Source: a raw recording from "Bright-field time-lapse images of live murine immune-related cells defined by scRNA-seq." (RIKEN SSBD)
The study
The depositors filmed single live mouse cells in bright field, then isolated each with an automated cell picker and assigned its type by single-cell RNA sequencing. One set covers three cell lines (T cell, leukemia, hematopoietic progenitor); the other covers primary peripheral blood mononuclear cells (CD4+ T, CD8+ T and B cells).

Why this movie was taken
It is one of many recordings in a collection pairing live images with sequencing-defined cell types, and was not chosen for any event. It follows one primary CD4+ T cell. Nikon Ti2-E inverted microscope, 20x objective, one focal plane, no fluorescent marker; grey level is optical contrast and depends on focus. 30 frames, 1 min apart, 0 to 29 min. The field is a 32 x 32 µm crop, enlarged 4x (bicubic) to 0.08 µm per pixel from 0.32 µm, so the enlargement adds no real detail. Contrast is fixed; no frames were dropped or averaged. The crop appears re-centred on the cell in each frame (inferred), so travel across the dish cannot be read. No treatment, stimulus or control is recorded; medium, temperature and substrate are unknown.

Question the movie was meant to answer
What do the shape, outline and internal contrast of this CD4+ T cell look like over 29 min, and do they change?

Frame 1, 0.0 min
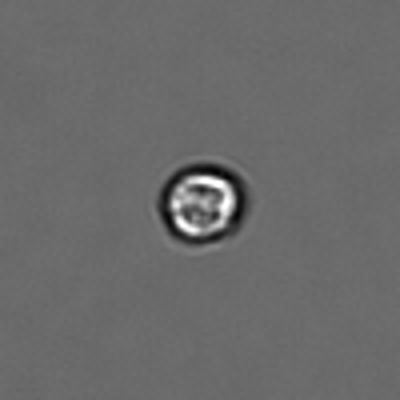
This is a single primary mouse CD4+ T cell, a helper lymphocyte that in the body circulates through blood and lymph nodes, testing MHC class II-bound peptides with its T-cell receptor. A resting T cell is known to be mostly nucleus, with dense heterochromatin and only a thin shell of cytoplasm holding a few mitochondria and the centrosome. Beneath the membrane, a cortex of actin and myosin, linked to the membrane by ERM proteins, keeps the cell round. When chemokine, adhesion or receptor signals loosen that cortex, the cell polarises, with an actin-rich front and a trailing uropod. The recording asks whether this cell holds its shape over 29 min without any recorded stimulus.

At the start the cell is round and unpolarised, about 7 µm across, which fits a small resting lymphocyte rather than an enlarged, activated blast. Its outline is intact but not perfectly circular: slight corners, with a faint shoulder on one lower flank, could be small ruffles or local cortical unevenness. No lamellipod or uropod is visible. The patchy interior probably reflects chromatin clumps and perinuclear organelles, though without a label, and with contrast that depends on focus, neither can be identified. One frame cannot establish viability or activation state.

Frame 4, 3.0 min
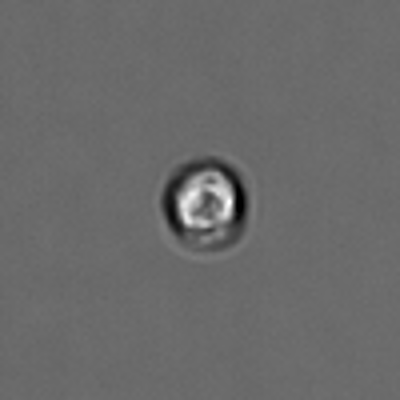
The T cell is actively reshaping, so its cortex is not holding a fixed sphere. It becomes angular and slightly elongated by 1 min, then a tilted oval at 2 min. By 3 min a broad, low-contrast cap occupies one side, and the refractile body, probably mostly nucleus, sits toward the other. Because the cap appears within a single minute, its growth was not captured.

The cap is probably thin cytoplasm pushed out by branched actin polymerisation, an early lamellipodium-like front. Its broad base and internal texture suit this, but a bleb, where pressure lifts membrane off a weakened cortex, is also fast enough. Rolling could instead bring a cytoplasm-rich side into view, and the interior pattern does rearrange every minute, as rotation, deformation or a focus shift would produce. The earlier shoulder is not traceable through 1 and 2 min, so it need not be the cap's precursor. No uropod is visible, so stable polarity is unproven.

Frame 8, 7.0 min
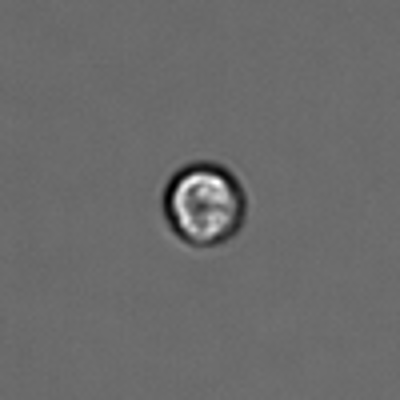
The T cell keeps deforming and recovering, so its cortex is active but has not settled into a front-rear axis. The cap is all but gone by 4 min, leaving a compact, nearly round cell. At 5 min the cell is a teardrop drawn to one narrow point, and by 6 min that point has gone, with only a faint fringe on one flank. At 7 min the cell is round again.

Each shape lasts under about two minutes, which probably reflects local cortical weakening or actin-driven protrusion, then actomyosin contraction restoring a sphere. The cap's rapid loss weakens my earlier preference for a lamellipodium-like front: a retracting bleb or a cell rolling fits equally well. The point could be a brief uropod-like tail, a small protrusion, or membrane pulled out by a substrate attachment. Repeated recovery suggests a living cell with an intact cortex. The interior pattern still changes every minute, so nuclear rotation cannot be separated from whole-cell rolling or focus.

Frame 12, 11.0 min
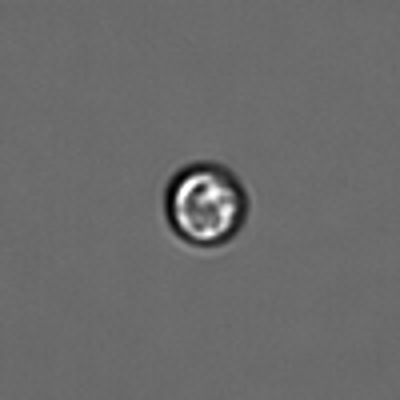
The T cell again deforms and recovers within about two minutes, and its interior stretches along with its edge, as it did in the 5-min teardrop. It is slightly angular at 8 min. By 9 min it is an oval roughly 8 by 6.5 µm, with a shallow waist on one flank and internal material extending into the narrower end; the refractile interior lengthens from about 5.3 to 6.3 µm. The cell is nearly round again, near 7 µm, by 10 min. Because the bulk contents stretch too, a simple peripheral bleb fits poorly. Uneven actomyosin contraction probably squeezed the cell, with its nucleus passively reshaped. Rolling of a rigid oval alone is somewhat less likely, since end-on it should look narrower than the round cell does, but that difference is only about half a micrometre.

At 11 min the outline stays round while the interior becomes asymmetric, with a notch facing one side. This could be an indented nucleus beside organelle-rich cytoplasm, but rotation or focus could also expose it. The cell still keeps no lasting front or uropod.

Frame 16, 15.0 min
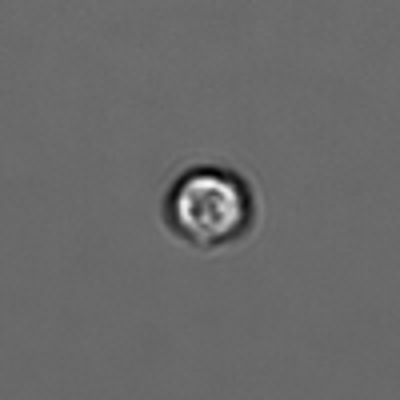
The T cell now keeps its main body compact while its edge deforms locally, so most of the cortex probably holds tension as small sites yield or push outward. It stays near 7 µm and only slightly angular through 12 and 13 min. At 14 min one flank is drawn into a blunt corner, and the rim of the neighbouring flank loses contrast. By 15 min the corner has largely subsided, and a small tip, roughly a micrometre wide, projects from that low-contrast flank.

The tip may be a short actin-driven protrusion, a small bleb or membrane held by the substrate. It lies on the side that carried the 3-min cap and the 5-min point, which hints at a locally weak or active patch of cortex that has not rolled away. The rim looks weakest on that side in most frames so far, however, so uneven optics could also make protrusions easier to see there. A uropod seems less likely, because nothing yet shows a lasting axis or an opposing front.

The 11-min notch is gone by 12 min, which weakens my reading of it as an indented nucleus, although rotation or focus could hide one.

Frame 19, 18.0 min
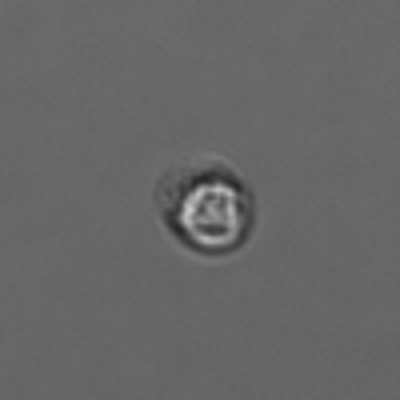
The T cell shows a broad, thin margin again, so it can repeat the kind of asymmetry seen at 3 min, this time on a different side. The small tip is gone by 16 min, too brief for an established uropod, and the body is compact and slightly angular. At 17 min the cell is a tilted oval with a faint fringe along one flank. By 18 min a low-contrast, textured cap extends about 2 µm from that side, with the refractile body, probably mostly nucleus, lying opposite.

The fringe may be the cap's precursor. The cap's uneven texture suits an actin-driven, lamellipodium-like sheet, but its pace cannot decide: blebs in other cells expand in about 10 to 30 s and retract over 1 to 2 min (PMC4632591), so one or several could have formed between frames. Rolling could still expose a cytoplasm-rich side. The cell's overall contrast also drops by about a quarter at 17 min, as the cell flattening or a focus shift would produce, and that alone could make a thin margin easier to see. Whether the cap persists will test for real polarity.

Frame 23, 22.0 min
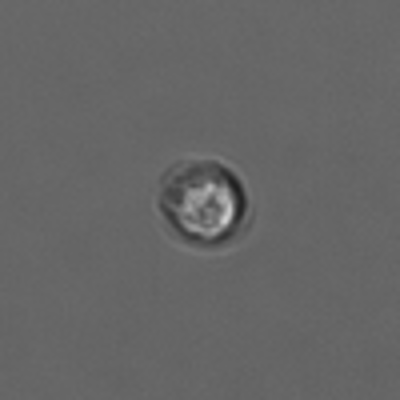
The T cell keeps a changing margin on one side for about four minutes, its longest continuous asymmetry so far, but at 21 min it bulges on the opposite side too, so any polarity is weak. The cap narrows at 19 min and shrinks to a thin margin by 20 min as the cell rounds up. At 21 min a textured lobe bulges again from the same flank while a crescent, about 2 µm deep, stands out on the opposite side. By 22 min the crescent has mostly drawn in, and the lobe has become a denser, blunt-cornered region beside the off-centre refractile body.

This waxing and waning probably reflects repeated actin-driven extension and actomyosin retraction where the cortex stays active or weak. Random rolling fits less well, since it should carry the cap around the cell, although rocking could hide and re-expose it. Repeated blebbing at weak spots also remains possible. The overall contrast stays low, so a flatter cell or a changed focus may be revealing thin margins that were hidden before. The opposing crescent is broad, not a narrow uropod, and the cell still lacks a clear front-rear axis.

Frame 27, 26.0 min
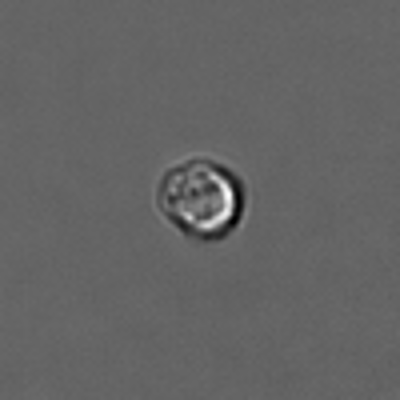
The T cell again protrudes on two opposite sides at once, then pulls both in, which argues further against one-sided polarity. At 23 min it is about 8 µm long, with the refractile body between a textured lobe on the earlier active flank and a smoother cap, about 2 µm deep, on the opposite side. The cap lies close to the crescent of 21 min, so that side has bulged, mostly drawn in and bulged again within two minutes.

By 24 min the cell is nearly round, and at 25 min it is compact with a strong rim, as a taller, rounder cell or a focus shift would give. Actomyosin contraction probably drew the edges in. The smooth outline suits a bleb, and its quick return is compatible with repeated blebbing, though a brief thin sheet remains possible and frames a minute apart cannot separate them.

At 26 min the earlier active flank is lobed and notched again. That site may be locally soft or rich in dynamic actin, unless rocking re-exposed it. No stable front or uropod has formed.

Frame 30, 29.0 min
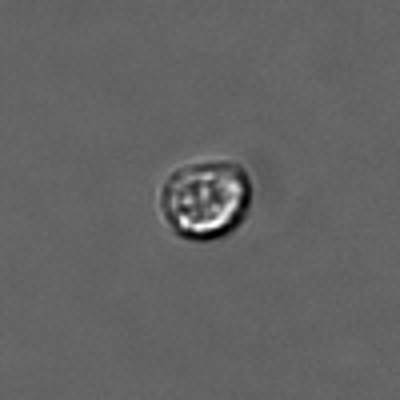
The T cell ends compact and without a lasting front or uropod, but its shape is still being remodelled. The lobed, notched flank of 26 min smooths by 27 min into a nearly round cell with only a thin low-contrast margin there. At 28 min the cell is about 7.5 by 6.3 µm and blunt-cornered at both ends. By 29 min it is an oval, about 7.5 by 6.3 µm, with its long axis turned well away from its 28-min direction and one flank flattened.

A second, out-of-focus body about 5 µm across, perhaps another cell or debris at a different height, lies 16 µm away at 27 min, about 8 µm at 28 min and beside the cell at 29 min. The oval's long axis points roughly toward it, but one frame cannot show contact or a response, and either partner could have moved.

Shifting actomyosin tension probably squeezes the cell and its nucleus along changing directions, although rolling could also swing the axis. The strong rim stays on much the same side while the cell's axis turns, so it is probably partly optical and weak evidence of polarity.

Repeated recovery without net enlargement suggests a living, deformable small lymphocyte. Without travel or an actin marker, migration and activation remain unresolved.

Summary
A small resting CD4+ T cell is known to be mostly nucleus inside a thin shell of cytoplasm, with shape set by a contractile actomyosin cortex. Where the cortex weakens or actin polymerises, the edge can move out; contraction then rounds the cell up. This movie fits that cycle, though no molecule was labelled.

The cell began round, about 7 µm across. It showed a broad cap at 3 min, lost it by 4, was drawn to a point at 5 and was round again by 7. Its whole body stretched to about 8 by 6.5 µm at 9 min and recovered by 10. A blunt corner formed at 14 min and a small tip at 15. From 17 to 22 min, a textured margin waxed and waned on one flank. At 21 and again at 23 min the cell bulged on two opposite sides, then compacted by 25. Further reshaping left an oval of about 7.5 by 6.3 µm at 29 min, when a blurred second body had come alongside. No lasting front or uropod formed.

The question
The movie answers partly. It clearly shows a small, compact T cell whose shape and outline change repeatedly: round at 0, 7 and 10 min, elongated at 9, tipped at 15, capped at 3 and 18, lobed at 22 and double-bulged at 21 and 23. These changes are mostly reversible, with no net enlargement.

Internal contrast also changes, from patches within an almost complete refractile ring at 0 min to an off-centre body at 22 and fine mottling beside a one-sided rim at 29. Overall contrast falls by about a quarter at 17 min and stays mostly low, while the background darkens by about 6% between 15 and 23 min, so optical conditions changed as well as the cell. Another CD4+ T cell from the same plate number changes the opposite way, from mottled to ringed, at about the same minute of its own recording. Nuclear deformation, rolling, flattening and focus shifts cannot be told apart in one plane. The frames cannot separate lamellipodia from blebs, or show migration or activation.

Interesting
1. The cell's protrusions recur on preferred sides: the cap at 3 min, point at 5 and tip at 15 share one side, and the margins from 17 to 22 min and the lobes at 23 and 26 share another. This suggests locally weak or actin-rich cortex. Confidence is low, since rocking could re-expose one side and the rim also tends to look weakest there. Imaging an F-actin reporter and a membrane dye in 3D every few seconds would separate sheets from blebs. Arp2/3 inhibition should suppress branched-actin sheets, and may promote blebs instead, as Arp3 knockdown does in primary CD8+ T cells (PMC7028084).

2. The cell's bulk contents stretch and recover within about two minutes around 5 and 9 min, suggesting a readily deformable nucleus. Confidence is moderate for body deformation, low for the nucleus. A live DNA dye in 3D, with and without myosin II inhibition, would test whether contraction squeezes it.

3. Broad margins dominate from 17 to 23 min, whereas most earlier deformations were brief. The cell could be flattening onto the substrate, or responding to light or culture stress, but the simultaneous fall in contrast means a focus change could simply have revealed thin margins. Confidence is low with one cell. Compare many cells in focal stacks on adhesive and non-adhesive surfaces, at varied light doses, with a viability dye.

